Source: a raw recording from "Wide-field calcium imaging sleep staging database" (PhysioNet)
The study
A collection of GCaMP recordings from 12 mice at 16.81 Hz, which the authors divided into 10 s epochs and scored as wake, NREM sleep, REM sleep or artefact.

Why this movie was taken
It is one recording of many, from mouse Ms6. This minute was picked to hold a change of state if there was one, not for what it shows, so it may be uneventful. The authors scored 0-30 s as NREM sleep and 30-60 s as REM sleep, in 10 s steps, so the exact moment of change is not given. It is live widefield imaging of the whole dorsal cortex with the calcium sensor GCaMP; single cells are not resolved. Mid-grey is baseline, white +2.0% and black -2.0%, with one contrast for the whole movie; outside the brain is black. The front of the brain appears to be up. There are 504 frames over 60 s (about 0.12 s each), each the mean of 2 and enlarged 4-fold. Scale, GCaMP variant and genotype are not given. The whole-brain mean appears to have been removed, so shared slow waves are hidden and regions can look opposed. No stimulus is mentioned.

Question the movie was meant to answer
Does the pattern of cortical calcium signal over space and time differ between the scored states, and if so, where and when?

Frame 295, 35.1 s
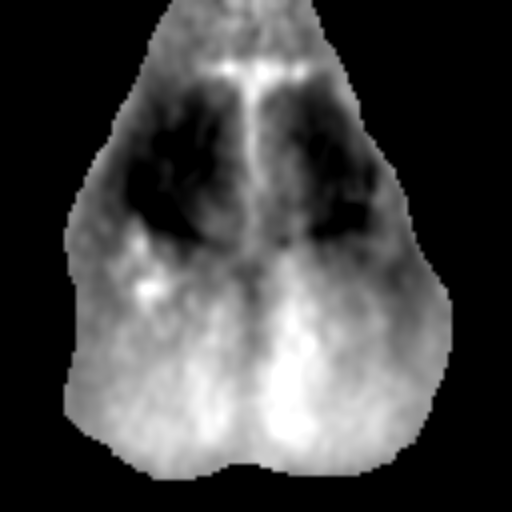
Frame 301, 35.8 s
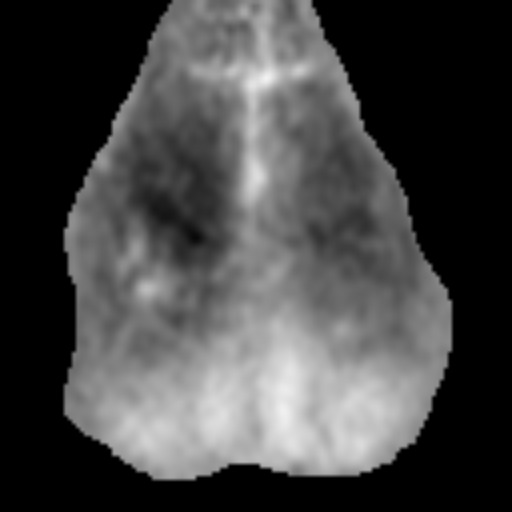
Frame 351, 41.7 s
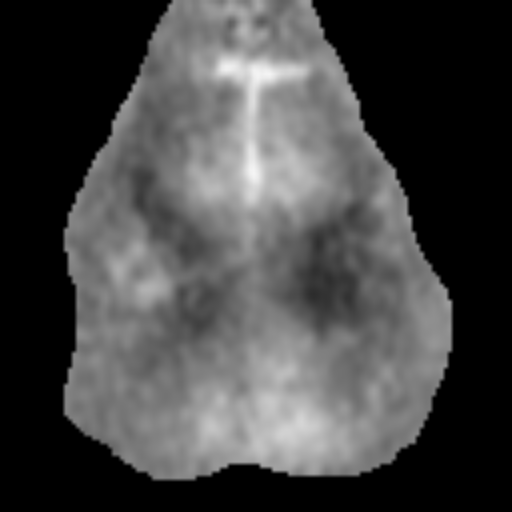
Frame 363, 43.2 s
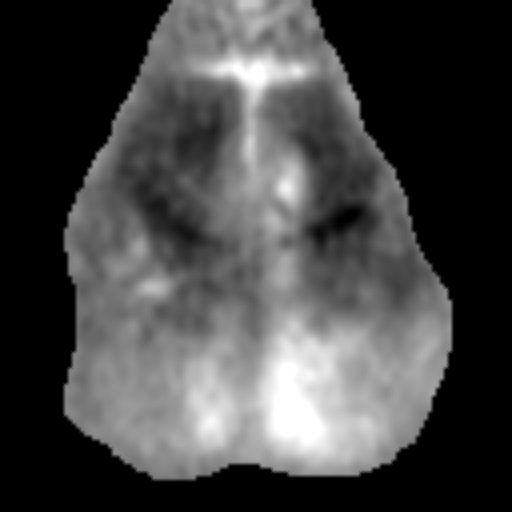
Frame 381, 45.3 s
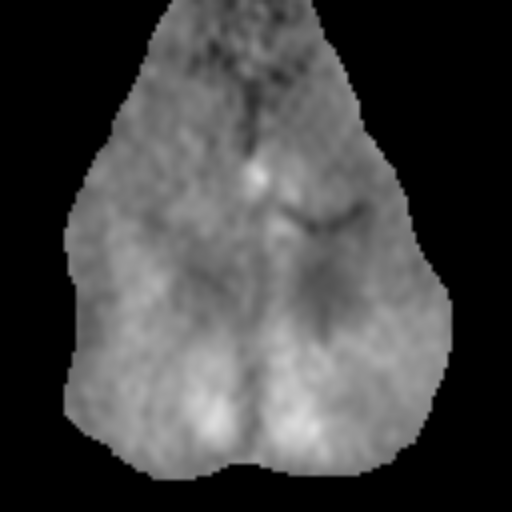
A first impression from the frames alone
Scored REM contains two spatial modes: an early occipital mode and a later occipito-parietal mode, changing around 46 s. Seen in frames: at 35.8–43.2 s the raised zone is confined to visual and retrosplenial cortex and parietal cortex is near or below the mean (39.2, 41.7, 42.7 s). From about 46.5–47.8 s to 55.8 s the raised zone extends forward to the suture-like line, so parietal cortex joins the high side (47.8, 49.5, 53.0, 54.2 s), while the posterior midline turns low. The summary describes one posterior-high REM bias. These frames suggest its membership changes, with parietal cortex switching sides. Inference: association cortex may be recruited as REM continues, or a slow vascular change may reshape the map.

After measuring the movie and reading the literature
REM brightness reaches parietal cortex in one bout
In one of three REM onsets filmed in one mouse, the bright zone at the back of the cortex took in parietal cortex for about ten seconds, but this was not a clean switch between two patterns, did not repeat in the same form, and could be a blood signal, which this record cannot test.

Two things come first. The tests that would decide cause, reflectance and EEG, EMG or eye video, are not in this record. And the test for two discrete modes came out against them.

Scored REM in this mouse brings a bright occipital and retrosplenial zone and a dark frontal zone. In one of three Ms6 NREM-to-REM movies, medial parietal cortex joins the bright side for about 10 s: -0.19% at 35-46 s, +0.62% at 46-56 s, while occipital cortex holds and lateral somatosensory cortex does not follow. The midline falls at about the same time.

This is not a switch between two modes. The early and late maps correlate 0.80, no cluster number is favoured, and a single step is within what slow random series give (42% against a 95th percentile of 47%). Clustering half the frames can lose the split. Right parietal cortex was already high at 33-35 s and had faded by 58 s. Nor is it one consistent wave: at 41-50 s the rise moves forward over about 3-4 s, but at 31.5-36.5 s parietal rises before occipital.

It does not clearly repeat. In fc4 the posterior zone spreads broadly, but its change map is no closer than chance windows (0.34, and 0.16 without midline). In fc9, a weaker bout, parietal cortex stays low for 30 s. Neither Ms10 movie shows a forward spread.

The processing could contribute. Subtracting one shared mean cannot make parietal gain on its neighbours, but regressing the global signal pixel by pixel could, and the record does not say which was done. Pair-averaging cannot make a change lasting seconds. The 60 s excerpt hides what follows.

On cause, published calcium imaging describes intermittent REM activation that often spreads from retrosplenial cortex (PMC9653484), which fits a variable posterior pattern. But REM also brings a slow blood-volume rise from retrosplenial cortex forward (PMC13408869), and parietal brightness here mirrors the midline (-0.85 to -0.89). That link is not specific, since similar coupling to the anterior midline occurs in NREM of three other movies, and the lead or lag is inconsistent.

I put a mainly neural variable pattern at 0.45, a vascular residual at 0.40, ordered discrete modes at 0.08 and mean removal at 0.07. Recruitment of association cortex is not shown. What is new is one example of a known kind. Reflectance for this minute, then many REM bouts aligned to theta onset, would decide.

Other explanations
(1) Haemodynamic residual or blood-volume wave, about 0.40. For: at 35-57 s parietal correlates -0.85 with posterior and -0.89 with anterior midline, against -0.17 and -0.27 in NREM of this movie; the change map is a midline strip with flanking patches; REM blood volume is published to rise first in retrosplenial cortex and reach the front about 15 s later (PMC13408869). Against: the timing is inconsistent. The main-movie midline leads by 1.2 s at best lag and in sigmoid fits (45.3 v 46.0 s), but half-crossings overlap (45.5-46.7 v 44.1-46.4 s), and in fc4 it lags (55.8 s). Anterior-midline anti-coupling is also present in NREM of fc4, fc9 and fc8 (-0.57 to -0.69), so it is not specific to this event. The midline strip also overlies medial cortex.
(2) Two discrete REM modes in fixed order with association cortex recruited late, about 0.08. For: full-data k-means and BIC. Against: surrogates, flat silhouette, fragile half-data split, parietal high at 33-35 s, fading by 58 s, 0 of 2 repeats.
(3) Artefact of whole-brain mean removal, about 0.07. Uniform subtraction cannot change contrasts between regions and parietal rises against lateral and occipital cortex; per-pixel regression of the global signal could, and cannot be excluded from this record.

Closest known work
NEAREST: PMC9653484 (opened, passages), mouse cortex-wide calcium imaging with global signal regression. Same: occipital/retrosplenial dominance in REM, motor low, intermittent activation often spreading from retrosplenial cortex, stronger in phasic REM; the Fig. 4c caption suggests it shows the spreading. Differs: one dominant REM component (27.5% of variance, next ones 1.1-3.3%); the passages read describe no early occipital then late occipito-parietal order. LEFT AS NEW: only one example of parietal cortex joining for about 10 s while the midline falls.
PMC13408869 (opened): slow posterior-to-anterior blood-volume spread from retrosplenial cortex around REM onset. Differs: vascular, begins about 50 s before REM, whole cortex.
PMC9705305 (opened): rat functional ultrasound; phasic REM occupies more time at posterior and medial sites, with longer, more extended vascular events. Differs: vascular, rat.
PMC7758068 (seen in search only): large blood-volume increases in mouse REM. No two-mode map in the abstract.

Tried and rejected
Two clusters: silhouette flat from k=2 to 5; split time not stable across half-samples. Step v drift and phase-randomised surrogates: inside the null. Sigmoids: parietal t0 46.0 s, width 1.2 s, R2 0.76 v linear 0.60; parietal-minus-lateral gave an implausibly sharp width and was not used; parietal-minus-occipital was slow (48.1 s, width 3.2 s; R2 0.76 v linear 0.71). fc4 change map v matched windows: not above chance. Consistent posterior-to-anterior wave: rejected, direction reverses at REM onset and the fc4 left side does not follow. Fast variance as a sign of recruitment: inconclusive. Excerpting: the 60 s cut hides REM after 60 s and truncates fc4. Averaging pairs of frames cannot make a change of seconds (inference).

